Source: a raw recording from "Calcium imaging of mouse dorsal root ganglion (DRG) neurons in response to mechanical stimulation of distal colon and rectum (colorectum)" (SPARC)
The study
The authors image whole DRGs still connected to the colorectum, ex vivo in warm Krebs solution, to find which sensory neurons respond to mechanical and chemical stimuli at the gut and where they lie in thoracolumbar and lumbosacral ganglia.

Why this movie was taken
It is one of many recordings across mice, ganglia and stimuli, not chosen for what it shows. It films the L6 ganglion of mouse 20200828 (zymosan group; sex and age not given). VGLUT2 neurons express GCaMP6f (brighter when calcium rises); widefield. From the file name, the stimulus is probably graded colorectal distension (15 to 60 mmHg); onset times are not recorded. "Lyr2" is not explained. Left: fluorescence as deposited, reduced in size. Right: same field, aligned, each spot's rise over baseline relative to its surroundings (black none, white 10%), lightly smoothed; it hides field-wide changes, and movement, focus shifts or debris can light it up. 175 frames, one in 7 of 1225, so brief events can be missed. No time stamps (complete recordings of this series last about 30 to 35 s); scale unknown.

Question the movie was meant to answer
Do any neurons in this ganglion change calcium during the recording, and if so which, when and for how long?

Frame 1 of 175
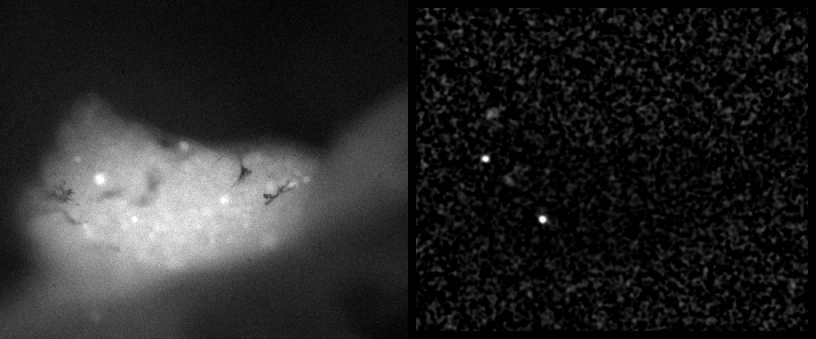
This is an L6 dorsal root ganglion, a packed cluster of sensory neuron cell bodies still wired to the colorectum. Each neuron sends one axon branch to the periphery and another toward the spinal cord. When the gut wall stretches, mechanically gated channels in the endings of colorectal afferents depolarise them, and spikes travel to the ganglion. Spikes invading a soma open voltage-gated calcium channels, and GCaMP6f brightens as calcium enters. Only a small minority of L6 neurons innervate the colorectum, under 10% in earlier tracing (PMC6513768), so distension, probably the stimulus here, should recruit few cells. Intracolonic zymosan makes mice hypersensitive to colorectal distension and is described as a non-inflammatory model (PMC3477568), but one ganglion cannot show that effect.

The ganglion glows diffusely because widefield light collects GCaMP6f from many overlapping somata. A few cells stand out, but resting brightness alone may reflect more indicator or higher calcium. The dark branching marks are probably pigment cells or vessels on the capsule.

Two small, separate neurons already sit well above their own baselines, one at the broad end beside the brightest soma and one deeper in the ganglion body. Their calcium is probably raised by ongoing firing or an earlier discharge; without a known onset, this cannot be called a distension response. The brightest soma is only faintly raised, possibly through movement or slow fading. A broad patch near the upper tip is also raised and could be movement or a soma lying out of focus. The other neurons show no clear rise.

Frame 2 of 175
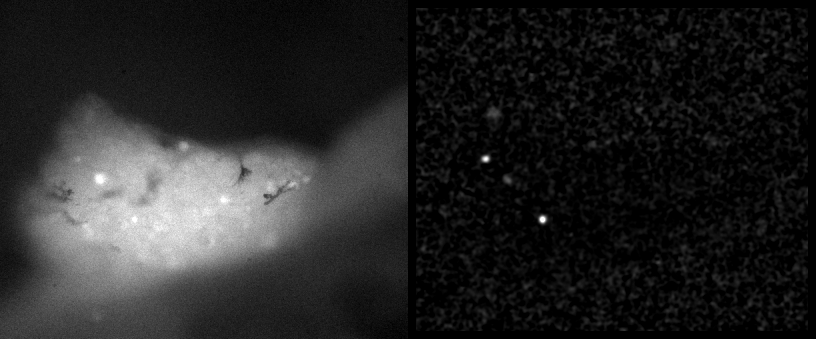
The same two neurons stay well above baseline and no other cell clearly joins them, so the ganglion's activity has not visibly changed. If this recording has the usual length for the series, only about 0.2 s has passed. Somatic calcium usually clears more slowly than that, as pumps and mitochondria remove it, and GCaMP6f adds its own lag. The persistent signal therefore fits either continued spiking or the slow tail of an earlier burst, and it makes a one-frame flicker unlikely.

Both signals coincide with small, discrete somata, which supports a cellular source. The brightest soma remains only faintly raised, as does the diffuse patch near the upper tip, so slight movement or focus shift still explains them as well as calcium entry does.

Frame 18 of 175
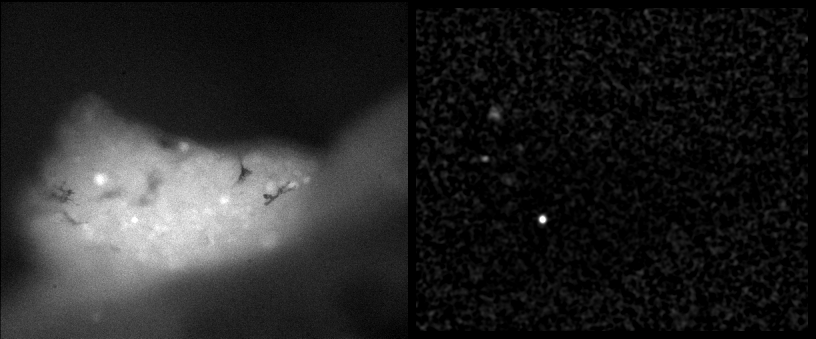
The two active neurons now part ways: the one beside the brightest soma loses more than half of its calcium signal, while the one deeper in the ganglion stays high. Both dip by roughly a fifth to a third around frames 4 to 7 and recover over the next few views, so the first neuron is still being reloaded until about frame 13. It then falls steadily, to about 40% of its earlier rise at frame 18, and its soma also dims in the direct fluorescence. At the usual recording length this decline takes about a second. That pace suits calcium being pumped out and sequestered once spiking slows or stops, with the indicator's own decay added.

The deeper neuron climbs to its highest level around frames 13 to 18, so it is probably still firing. The later divergence argues against whole-ganglion movement and for separate afferent inputs or spontaneous discharge, while the brightest soma holds steady throughout. The whole ganglion shifts very slightly from about frame 7, which might be a pull from the distending gut; the first neuron falls silent while that shift is held, so the pull is not sustaining its firing. The diffuse patch near the upper tip waxes and wanes, perhaps a deeper, defocused soma or movement. No other neuron clearly joins in.

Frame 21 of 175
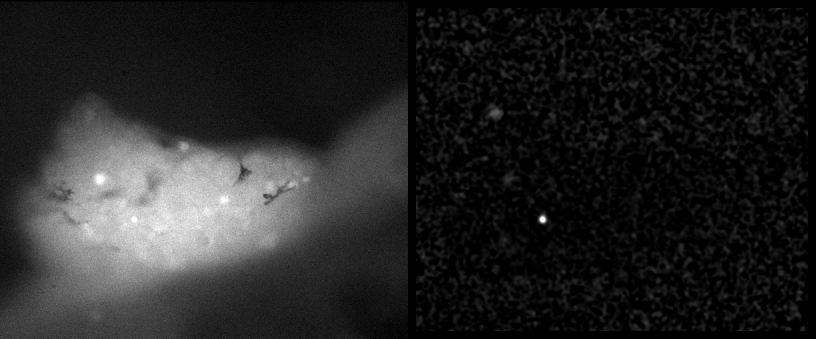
The neuron beside the brightest soma nearly finishes recovering. Its weak spot is still visible at frame 19, fainter at frame 20, and only just above the background at frame 21, about half a second after the last note if the recording has the usual length. A steep fall followed by a weaker tail is what I would expect once spiking stops or becomes sparse: pumps and mitochondria clear the remaining calcium while GCaMP6f releases its own. A residue of perhaps a fifth of the original rise remains, so very low-rate firing could still be hidden in the tail.

The deeper neuron stays strongly raised in every view, so its calcium entry probably continues and is being balanced by clearance. That suits sustained discharge, as in a slowly adapting or spontaneously active afferent. The patch near the upper tip and the brightest soma remain only weakly raised, with no clear transient. No new neuron is recruited, leaving one strongly active cell.

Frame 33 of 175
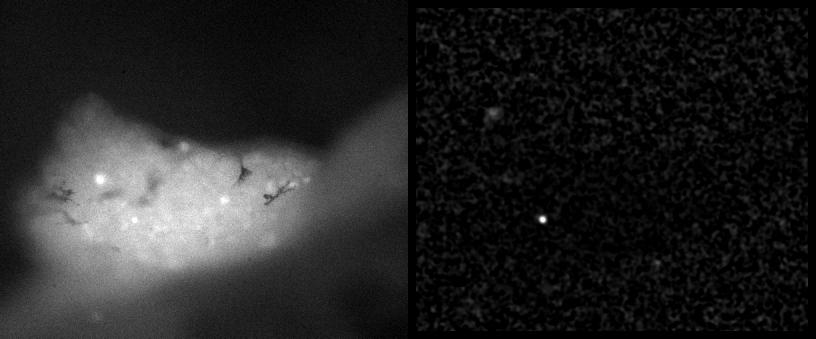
The deeper neuron keeps its calcium high for roughly another two seconds, if the recording has the usual length, while the neuron beside the brightest soma clears the last of its calcium, a slow tail lost in the background by about frame 31. The deeper signal drops by about a quarter around frame 25, when its soma also looks a little fainter in the direct fluorescence, then returns by frame 27. Like the dip near frame 5, this could be a short pause in firing that lets clearance briefly outpace calcium entry. Because the signal does not decline overall, the tail of a single earlier burst is becoming less likely than repeated or sustained discharge.

The ganglion settles back at frame 32 after a slight displacement held since frame 7, about 25 frames. At 0.2 s per frame that is 5 s, the step length of the published distension protocol for this preparation (PMC6513768), so the displacement probably marks one pressure step. The deeper neuron fires throughout it but was active before it began. The patch near the upper tip fluctuates weakly. A faint spot near the ganglion's lower margin at frame 33 sits on a speck of dust and is not recruitment.

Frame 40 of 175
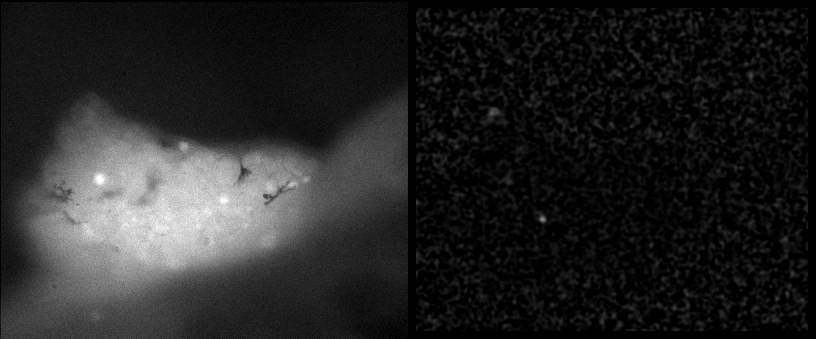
The deeper neuron is now clearing its calcium, so its firing has paused or slowed sharply. Its signal stays high until about frame 35, is clearly weaker by frame 37, and shrinks to less than half by frame 40, roughly a second if the recording has the usual length. Its soma also fades toward the surrounding glow in the direct fluorescence, while the brightest soma and other bright cells keep their brightness, which argues against a general focus shift. Unlike the brief dips near frames 5 and 25, this fall continues, as expected when pumps and mitochondria outpace calcium entry.

The fall begins about half a second after the ganglion settled back at frame 32, so release of a pressure step could have removed the neuron's drive, although the end of a spontaneous bout would look the same. The decline resembles that of the first neuron, which began about four seconds earlier while the ganglion was still displaced, so the two were not silenced by one event. The patch near the upper tip stays weakly raised, and no new neuron clearly joins.

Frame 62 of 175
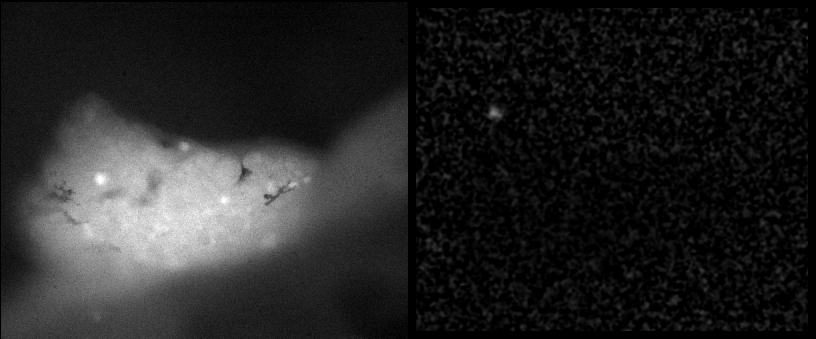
The deeper neuron fires again and then falls silent. Its calcium jumps between frames 40 and 41, peaks by frame 44, and its soma stands out again in the direct fluorescence, so calcium entry must have resumed. The ganglion shifts again at frame 40, as it did at frame 7, and the jump follows within about 0.2 to 0.4 s if the recording has the usual length. A second pressure step exciting this afferent is therefore plausible. The signal then decays by frame 50 while the ganglion stays displaced, as in an adapting afferent, and leaves a weak tail of about a tenth of its earlier rise around frames 55 to 62. A spontaneous burst that happened to start then is not excluded.

Meanwhile the patch near the upper tip peaks around frames 49 to 51 and stays raised. It keeps one rounded outline, two to three times as wide as the active somata, without the paired dark edge that movement would leave. In a companion recording that appears to show this ganglion at another focus, a soma at this site fires strongly. A neuron blurred by lying out of focus is therefore the likelier source here, although its slow wavering could still include some movement. No other neuron clearly joins.

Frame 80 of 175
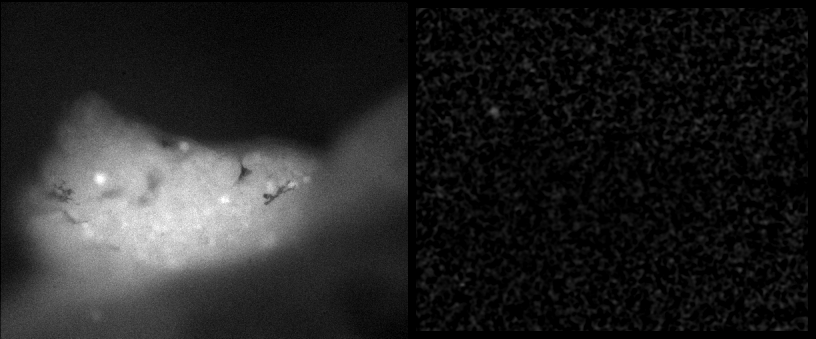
Both small neurons stay at or close to baseline, so neither shows another detectable burst over roughly three and a half seconds, if the recording has the usual length. The ganglion settles back at about frame 65 and shifts a third time at about frame 73, again like a pressure step ending and the next beginning. The deeper neuron, whose calcium jumped with the shift at frame 40, does not answer this one by frame 80, so it does not follow each step reliably. Adaptation or desensitisation could explain that, but so could an earlier coincidence. Sparse single spikes could also go undetected.

The patch near the upper tip stays raised rather than fading, with a shallow dip around frames 72 to 74 and recovery by 75, and only starts to drop at frame 80. If its source is a soma lying out of focus, that cell has kept firing, or has refilled repeatedly, for many seconds across the ganglion's shifts in both directions. A patch made by displacement alone should have followed those shifts. No new neuron is recruited.

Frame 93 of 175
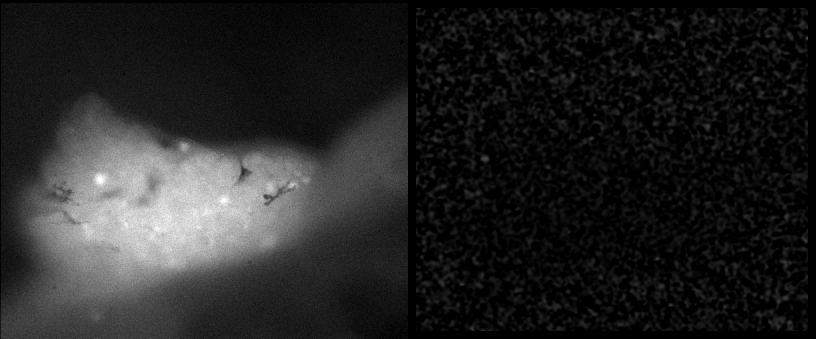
The patch near the upper tip gives up its signal and a neuron beside the brightest soma begins to raise its calcium. The patch loses about half its rise by frame 82, lingers to frame 86, and reaches the background by about frame 93, some two and a half seconds after it began to drop if the recording has the usual length. That gradual ending suits an out-of-focus neuron whose firing tapers while calcium is cleared. It happens while the ganglion stays displaced, so settling tissue is a poor explanation.

A compact, weak signal then appears at frame 90 beside the brightest soma and holds its place through 93. It sits exactly where the first neuron was active at the start of the recording, so this is very probably the same cell firing again. Its rise in the direct fluorescence is only about 4%, but it lasts in every view. It starts more than three seconds after the ganglion's shift at frame 73, too late for a simple onset response to a pressure step; a slowly building tension, a contraction of the gut or spontaneous discharge would fit better. The deeper neuron shows no new burst.

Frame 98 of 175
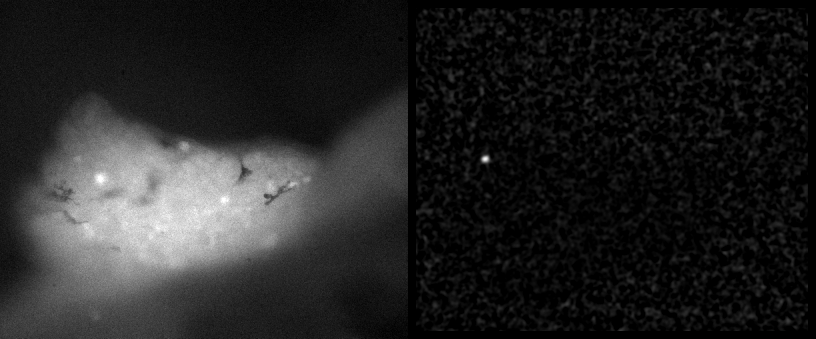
The neuron beside the brightest soma is now clearly loading with calcium for a second time. Its signal roughly triples from frame 93 to 98 without moving or spreading, over about a second if the recording has the usual length. Its small soma also becomes just discernible in the direct fluorescence, while its neighbours stay steady, which favours calcium entry over tissue movement.

GCaMP6f reports a single spike's rise much faster than this, so the ramp probably reflects repeated spikes adding calcium faster than pumps and mitochondria remove it. The spot coincides with the soma active at the start of the recording, so the same neuron has begun a new bout after about 14 s of silence. The ganglion settles back at about frame 98, yet the signal is still climbing there. Tension in the distended gut is therefore unlikely to be the only drive, and spontaneous discharge or a delayed after-effect of stretch is at least as plausible. The deeper neuron remains quiet, and no other cell joins.

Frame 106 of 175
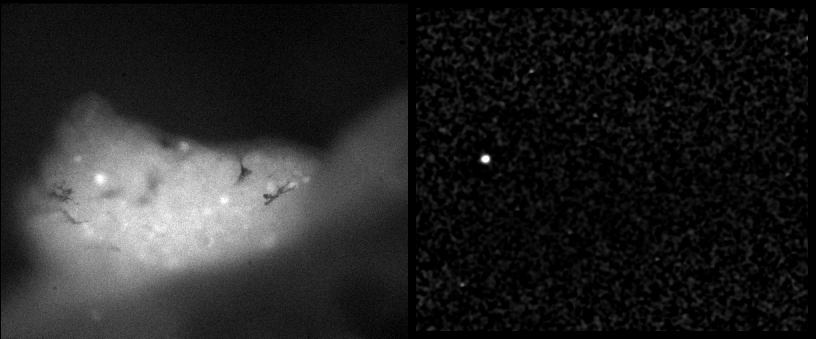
The neuron beside the brightest soma keeps loading with calcium, so its firing probably continues or intensifies rather than ending as a brief burst. Its signal climbs from about 12% at frame 98 to about 20% at frame 105, roughly a second and a half if the recording has the usual length. The soma now stands out as a distinct small cell in the direct fluorescence, while the brightest soma and other neighbours hold steady, which makes tissue movement an unlikely source. The peak exceeds that of its first bout.

Nearly all of this climb falls between frames 98 and 105, when the ganglion lies back in its resting position and the gut is probably not being stretched. Growing gut-wall tension therefore explains it poorly. Spontaneous bursting, or an after-discharge that outlasts the previous stretch, fits better. The deeper neuron stays silent. From frame 105 the ganglion shifts again, and the faint specks at frame 106, some off the ganglion, are dust and edges displaced against it, not recruitment.

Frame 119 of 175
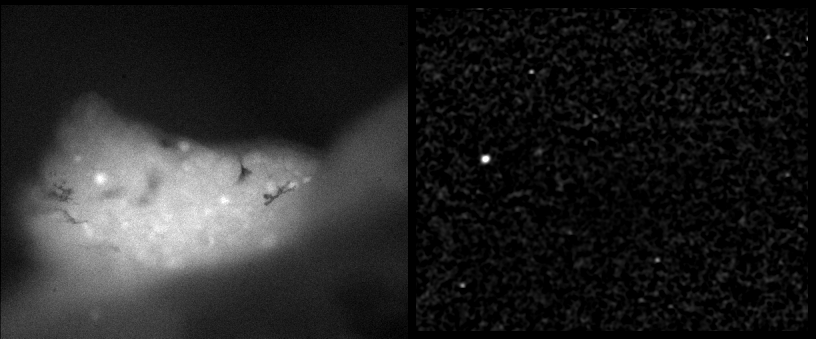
The neuron beside the brightest soma keeps its calcium high throughout this interval, about two and a half seconds if the recording has the usual length, so it is probably still discharging. Its signal never gaps and eases only slightly, and its small soma stays distinct in the direct fluorescence. In its first bout it lost most of its calcium within about a second and a half once firing slowed, so the tail of a finished burst is unlikely here. Renewed entry must roughly offset pumps and mitochondria.

The patch near the upper tip also responds. It rises from background at frame 106 to about 6% by frame 109, then fades over the next one to two seconds to a weak remainder at 119. A quick rise and slower fall at one rounded site is what a burst in an out-of-focus neuron would produce. It begins about half a second after the ganglion's shift at frame 105 but fades while that shift is held, so displacement alone does not explain it; a phasic response to a pressure step is the better guess. The specks off the ganglion stay lit in fixed places and reflect the displacement. The deeper neuron stays quiet.

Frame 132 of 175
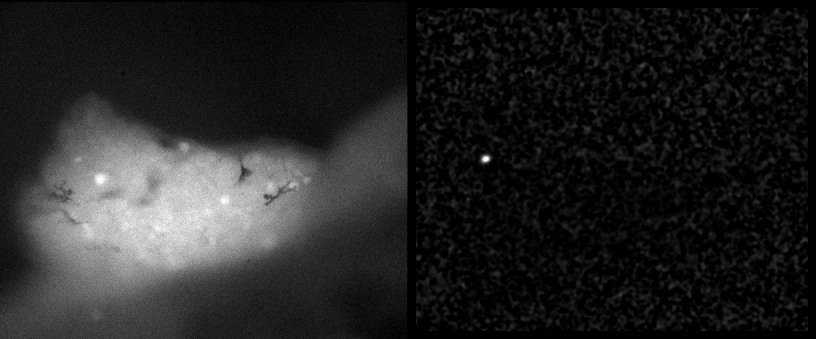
The neuron beside the brightest soma is still holding its calcium high, now for more than six seconds since it became clearly active, if the recording has the usual length. That is far longer than it took to clear most of its calcium after its first bout, so spikes are probably still driving entry. The level is easing, though: it slips from about 18% at frame 122 to 13 or 14% at frames 129 to 132, while its small soma stays distinct in the direct fluorescence. A gradual slowing of discharge, as in an adapting or tiring afferent, would produce this.

The ganglion returns to its resting position at frame 130, and the specks seen on and off the ganglion are gone by 132. The displacement lasted about 25 frames, like the earlier ones, which fits another pressure step. The neuron's signal survives the return and shows no abrupt drop with it, which strengthens the case for real calcium entry and shows that firing does not depend moment by moment on the stretch. The deeper neuron stays quiet and the patch near the upper tip has faded.

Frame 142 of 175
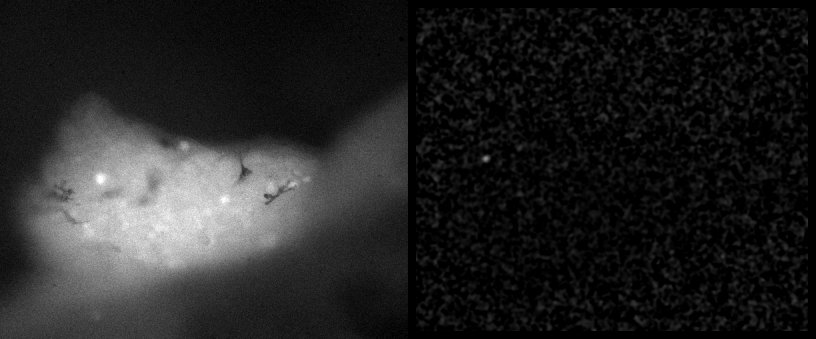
The neuron beside the brightest soma is now losing calcium, so its discharge is probably slowing or has stopped. Its signal stays at about two thirds of its peak to frame 135, then weakens step by step to less than a third of the peak at frame 142, just over a second if the recording has the usual length. Its small soma also sinks back toward the surrounding glow in the direct fluorescence while the brightest soma beside it holds steady, which argues against a focus shift.

This steeper fall follows a gradual easing before frame 130 and starts about a second after the ganglion returned to rest. A loss of this kind suits firing that tapers off while pumps and mitochondria catch up, as in an adapting afferent or one whose stimulus has been withdrawn, but the end of a spontaneous bout would look the same. Recovery is not complete, and the deeper neuron's earlier rebound warns that this could be a pause. No other neuron joins.

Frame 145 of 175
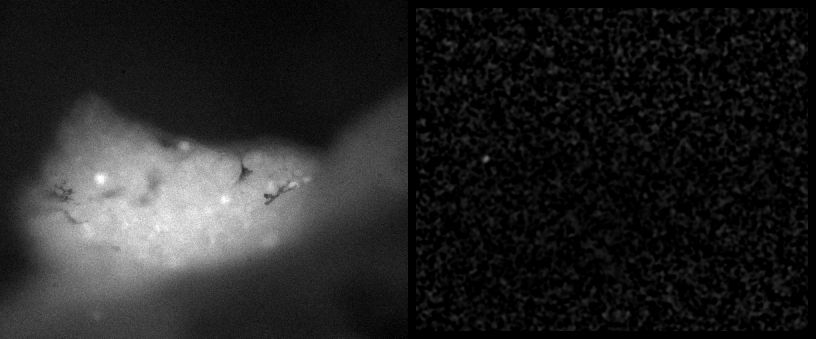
The neuron beside the brightest soma has not finished clearing its calcium: its signal persists as a small, faint spot and barely changes to frame 145, over about half a second if the recording has the usual length. The loss is slower than the step-by-step fall before frame 142. Pumps and mitochondria remove calcium more slowly as its level nears rest, and GCaMP6f adds its own lag, so a slow tail is expected even after spiking has stopped. Occasional spikes could also prop up this remnant, and the small frame-to-frame differences are too close to the background flicker to tell these apart.

The soma is hardly distinct from the surrounding glow in the direct fluorescence, while the brightest soma beside it stays steady, so this still looks like recovery within one cell. No rebound is visible yet, the deeper neuron shows no clear burst and no other neuron joins.

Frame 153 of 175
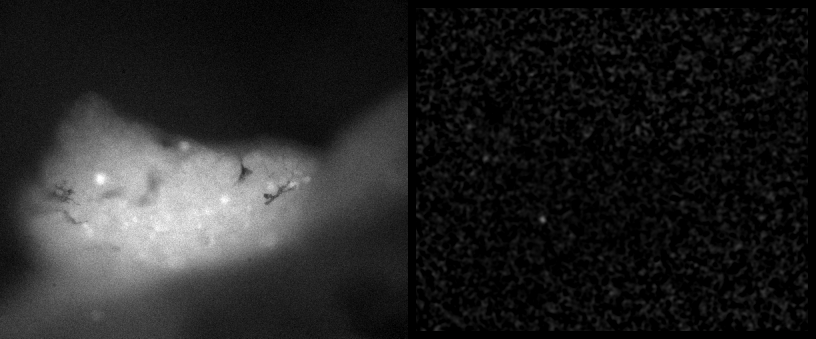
The deeper neuron begins loading with calcium while the one beside the brightest soma is still clearing. The deeper signal edges above background at frames 145 to 146, is a faint spot at 148, and is clear from 150 to 153, so it builds over a second or more if the recording has the usual length. A small soma is just discernible there in the direct fluorescence while its neighbours hold steady, which favours calcium entry, probably from repeated spikes. The spot coincides with the deeper neuron that fired early on, so this is a new bout in that cell after about 17 s near rest. It reaches only about a third of its early level.

The bout starts about three seconds after the ganglion last settled back to rest, with no new shift, so it is probably spontaneous or a late after-effect rather than a response to stretch. The other neuron keeps about a fifth of its peak as a slow tail without rebounding. The near-handover need not mean coupling: separate afferents with different thresholds or adaptation, or independent spontaneous firing, would do the same. Faint flecks near the upper tip and upper edge are too weak to count as recruitment.

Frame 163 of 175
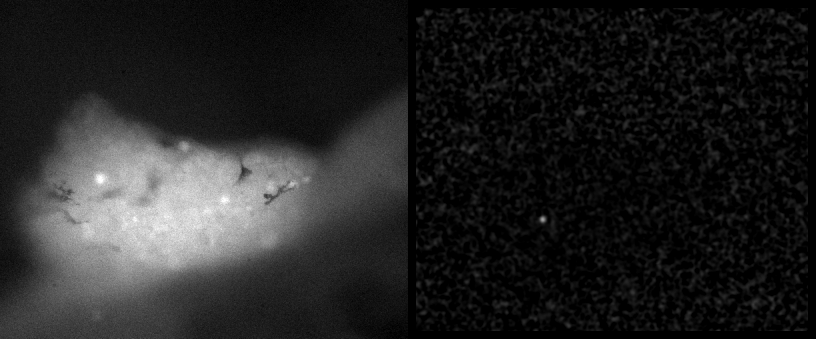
The deeper neuron fires in separate bouts rather than steadily. The calcium it gained by frame 153 falls to less than half by 159, then builds again from 160 and by 163 slightly exceeds its level at the start of this interval. The fall takes about a second and the rebound somewhat less, if the recording has the usual length. Spiking probably paused or slowed long enough for pumps and mitochondria to lower calcium, then resumed with more or faster spikes. The signal returns at exactly the same small soma while bright neighbours hold steady, so a focus shift is unlikely. The ganglion lies still, so this irregular bursting is probably spontaneous.

The neuron beside the brightest soma fades to a residue of about a tenth of its peak, so its recovery is nearly but not quite complete. Beyond it, farther toward the upper tip and outer edge, a hazy trace of only 2 or 3% emerges from about frame 159. It lies well clear of the first neuron, by several soma widths, and may be a third neuron starting to load, though it is still too faint to be sure.

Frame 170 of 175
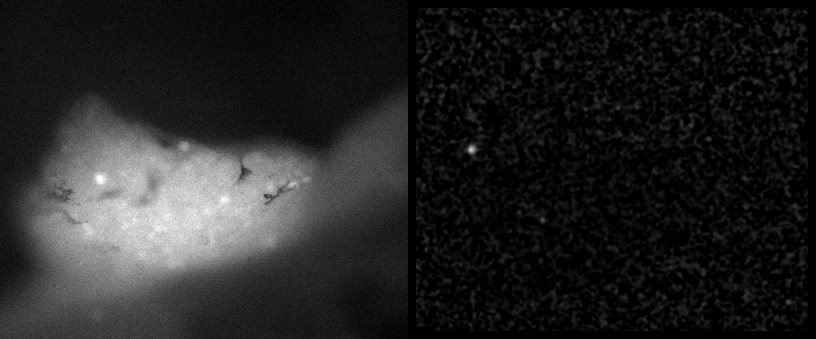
A third neuron loads with calcium as the deeper one clears. The deeper neuron peaks around frames 164 to 165, then fades to a weak remnant by 170, about a second if the recording has the usual length. Its soma sinks back into the surrounding glow in the direct fluorescence, so this bout has probably ended or paused.

The new signal is a hazy trace at frame 165, grows slowly through 168, and becomes a strong, compact spot between 169 and 170, as an acceleration from sparse to rapid spiking would produce. It lies several soma widths from the neuron beside the brightest soma, toward the upper tip and outer edge, and that neuron's own site shows only its faint residue and no rise. The brightest soma has not moved, so this is a separate cell rather than the first neuron displaced. A faint soma just begins to show there in the direct fluorescence.

Neuron-to-neuron gap-junction coupling, rare in healthy DRG but seen in about 12% of neurons after colonic inflammation (PMC4602093), should favour joint firing, not alternation. The ganglion is still at rest, so independent spontaneous bursting fits better.

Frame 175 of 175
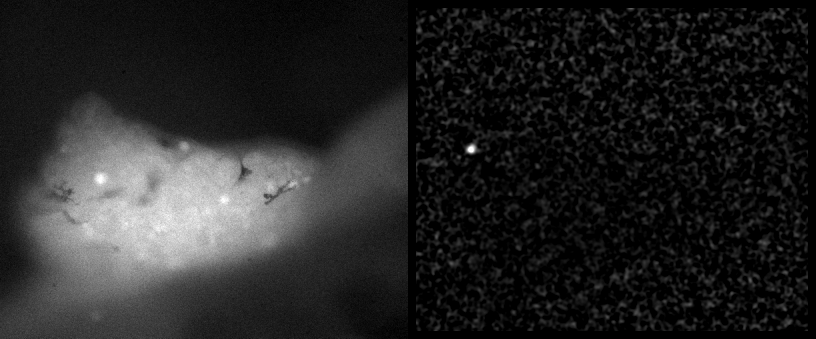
The third neuron is still loading with calcium as the recording ends, so its bout is probably sustained firing. Its signal strengthens from about 12% at frame 170 to 16 to 18% at frames 173 to 175, without moving. A small soma is now just discernible there in the direct fluorescence while its neighbours hold steady, which makes local movement unlikely. Its steep rise, mostly within about a second after a faint prelude, is faster than the second build-up of the neuron beside the brightest soma, perhaps because its spiking began at a higher rate.

The deeper neuron keeps a weak tail through the last frames, so its recovery is nearly but not fully complete, and the neuron beside the brightest soma has only a trace left. The grainier map at frame 175 is field-wide noise, not recruitment.

Across the recording, clear activity stays confined to three small somata plus the blurred patch near the upper tip. Two of the neurons fire in repeated, separately timed bouts; the third fires once, after the ganglion's last shift. None of the three follows every shift of the tissue, so most of this discharge is probably spontaneous or an after-effect rather than locked to each pressure step. The last bout's duration is unknown.

